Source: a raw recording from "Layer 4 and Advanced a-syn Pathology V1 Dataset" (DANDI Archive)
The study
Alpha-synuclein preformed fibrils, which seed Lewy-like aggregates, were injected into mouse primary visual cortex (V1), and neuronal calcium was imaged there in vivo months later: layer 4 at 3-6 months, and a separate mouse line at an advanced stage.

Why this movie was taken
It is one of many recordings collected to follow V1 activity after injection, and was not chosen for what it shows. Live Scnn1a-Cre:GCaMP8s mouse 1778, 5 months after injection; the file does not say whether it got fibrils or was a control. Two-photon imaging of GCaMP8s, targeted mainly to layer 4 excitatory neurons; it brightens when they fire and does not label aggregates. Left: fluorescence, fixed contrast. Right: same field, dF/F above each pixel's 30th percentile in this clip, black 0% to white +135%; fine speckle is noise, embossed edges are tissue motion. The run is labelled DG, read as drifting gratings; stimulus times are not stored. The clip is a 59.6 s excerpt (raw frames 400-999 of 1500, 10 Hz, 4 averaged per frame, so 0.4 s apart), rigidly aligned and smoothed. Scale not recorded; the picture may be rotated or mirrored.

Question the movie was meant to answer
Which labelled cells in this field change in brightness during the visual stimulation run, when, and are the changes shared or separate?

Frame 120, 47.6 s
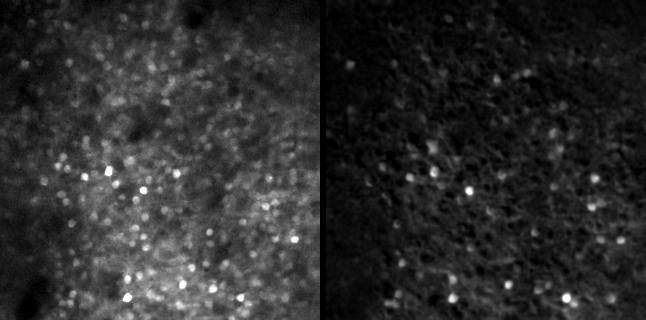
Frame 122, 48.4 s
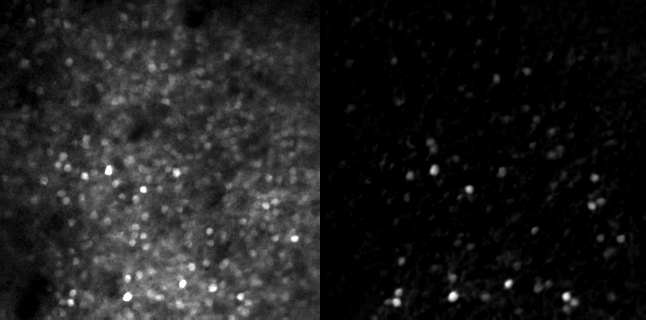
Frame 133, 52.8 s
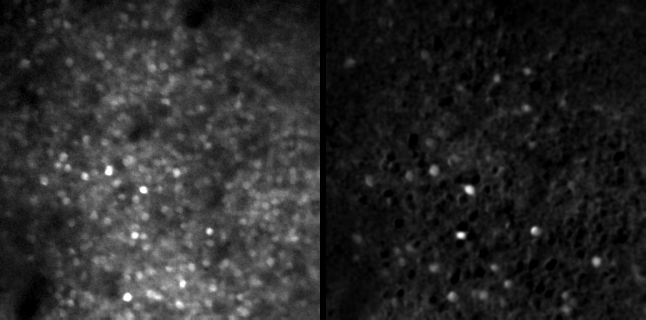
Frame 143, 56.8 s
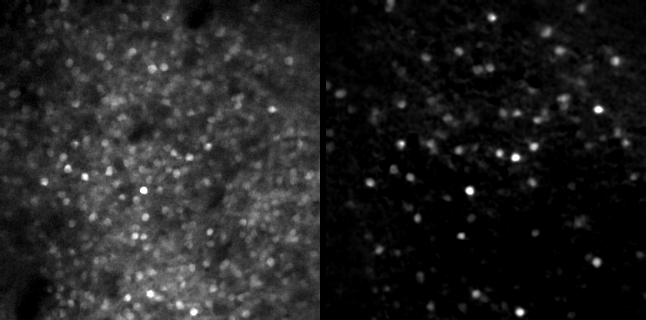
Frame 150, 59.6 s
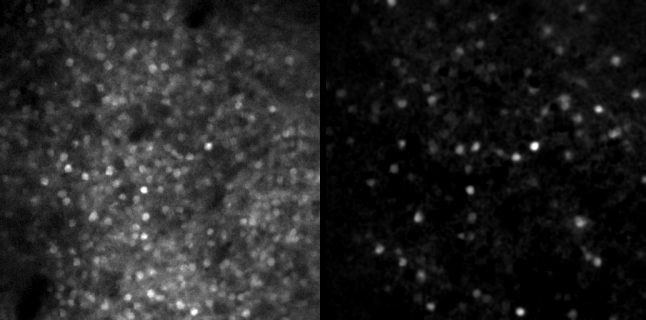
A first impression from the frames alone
After about 53 s a largely new population takes over and the earlier leaders go dark. Seen in frames: several of the strongest cells at 56.0-59.6 s, including those right of centre, are not conspicuous in earlier sampled frames. The brightest flank neuron and its upper neighbour, which led many earlier frames, are weak or dark, and much of the lower field is black at 56.8 s. The recurrence seen earlier also stops here. Inference: a change of behavioural state or stimulus block could recruit a different assembly. A lasting axial shift of the tissue could instead bring other cells into the plane, since an alignment shift was noted at 52.8 s. The persistently active central neuron is visible on both sides of the change, which argues against a large focus jump but not a tilt.

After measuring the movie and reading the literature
Neurons lighting up late share activity elsewhere
About 54 seconds into this recording of mouse visual cortex, a scattered group of mostly dim neurons lit up within a few seconds, and 17 of 21 that could be followed were also active, and loosely active together, in another recording of the same patch, so they are mostly not new cells, although a small focus change cannot be fully excluded.

The two checks that would settle this, a z-stack and behavioural or stimulus records, are not in the files. What follows is therefore a judgement on indirect tests.

The first reader was right that the active cells change near the end. From about frame 137 (54.4 s), 56 of 350 ROIs rise above their earlier range, and 24 of the 40 leading cells in the last window never reach half that level elsewhere. It is not a clean handover: 19 of the last block's 40 leaders had led before, the bright flank neuron was already quiet by frames 91-120, and the lower field had declined since about frame 60.

The strongest evidence comes from another grating run of the same mouse and field. Of 21 late-only cells followed, 17 are active there and 168 of 210 pairs are positively correlated (mean 0.278, null 0.03), including pairs over 60 px apart. This meets the reader's own refutation condition for new cells. Part of that correlation is a shared fall in activity; in frames 1-100 alone it is 0.102 (p = 0.004), or 0.131 after removing slow trends (p = 0.0003), and after frame 110 it is not significant. Groups taken from some other times in this movie are also co-active there, so the late group is one of several.

Against a lasting focus shift, sideways movement is small, and somata that were quiet earlier dip at frames 133-144 but largely recover by 145-150, while 12 of 21 late cells stay above half their peak. For a focus effect, only 13 of the 21 were separately visible beforehand, the quiet pattern falls to r 0.85 in the middle of the event, and the other movie's quiet somata also change near the time its late group goes off (r 0.97 to 0.77). I put lasting focus change at about 10%, and brief movement or neuropil brightening as a contributor at about 35%.

Frame averaging (0.4 s) and smoothing cannot make a rise that lasts seconds in separated somata, but they hide its fine order. The single plane allows a depth effect. The excerpt exaggerates novelty, because cells appearing last have no later frames in which to be seen again. The 30th-percentile display was avoided by measuring the left panel.

Seen: late recruitment, and shared activity of the matched cells in one other clip. Untested: cause, stimulus or state, and any link to alpha-synuclein. Recurring and transient ensembles are known in awake mouse visual cortex (PMC8376248), and state reshapes responses (PMC9481246). What remains is one instance of a known kind.

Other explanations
(a) Lasting axial shift or tilt as the main cause: about 10%. No depth-calibrated control could be run.
Against: earlier-quiet somata recover. The share losing over 0.05 is 29% of 92 at frames 133-137, 16% of 110 at 139-144 and 2% of 91 at 145-150, while 12 of 21 late cells remain over half peak. In 29 quiet overlap somata the pattern is r 0.93 with reference at 145-150 (0.97 at 1-30), against 0.26 with the other session, which shows the measure can register a different image but not necessarily depth; change toward that session has slope -0.10. The 100 quietest somata keep r 0.94-0.96 at frames 133-150, but choosing the quietest over the whole clip favours stability.
For: r falls to 0.85 at frames 139-144. Quiet somata not screened on late frames fell to r 0.44-0.61 (biased to risers). In rec_16239273, 89 somata quiet in frames 1-100 fall from r 0.97 to 0.77 after about frame 115, near where the late group goes off, or 0.90-0.94 for whole-clip quietest; a depth change there could make part of the shared slow pattern. Main late blocks resemble the other session slightly more (0.767-0.779 against 0.711-0.762, active cells included).
(b) Brief motion or neuropil brightening added to activity: about 35% as a contributor, not exclusive.
(c) Clip-edge selection: a real contributor. A final window has no later frames to show recurrence; it does not make the joint rise.
(d) Fibril pathology: no evidence; treatment unknown.
(e) Bleaching or display scaling: rejected as cause; the rise is in raw left-panel contrast within a few frames.

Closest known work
Nearest: PMC8376248 (opened, passages). Same: two-photon imaging of awake mouse visual cortex, co-active ensembles in spontaneous and evoked activity, some recurring across sessions and some transient; only about 37-42% of active neurons common to sessions 5 min apart. Differs: layer 2/3, 5-min sessions, followed to 46 days, no fibril study. Left as new: only this instance, in mainly layer 4 labelled cells, inside a 60 s clip.
PMC9481246 (opened, passages): behavioural state changes the similarity of visual population responses. Same: candidate cause. Differs: repeated natural movies with pupil and running data.
PMC8643497 (opened, passages): fibril-seeded mice, layer 2/3 somatosensory cortex, more activity and whisking-related synchrony. Differs: area, layer, injection site; has controls.
PMC7318612 (not opened, abstract): axial motion artefacts in behaving mice; bears on rival (a).
PMC6971207 (not opened, abstract): layer 4 V1 calcium imaging with gratings over days.

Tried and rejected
Below-floor test alone: pointed to a plane shift, but many of the 41 fallers varied earlier and dropped from about frame 120, so it cannot separate silenced tonic cells from defocus. First quiet-ROI test: ROIs found by brightest frames favoured risers (23 of 90 up, at most 3 down); replaced by structural ROIs. 'All 21 somata visible before': withdrawn after the random-position control. Matching rec_16239269 (same mouse, 4 months) gave 0.095, as low as another mouse (0.094), so cells could not be followed there. Not run because data are absent: z-stack comparison, raw frames 1000-1499, running and pupil, stimulus times.

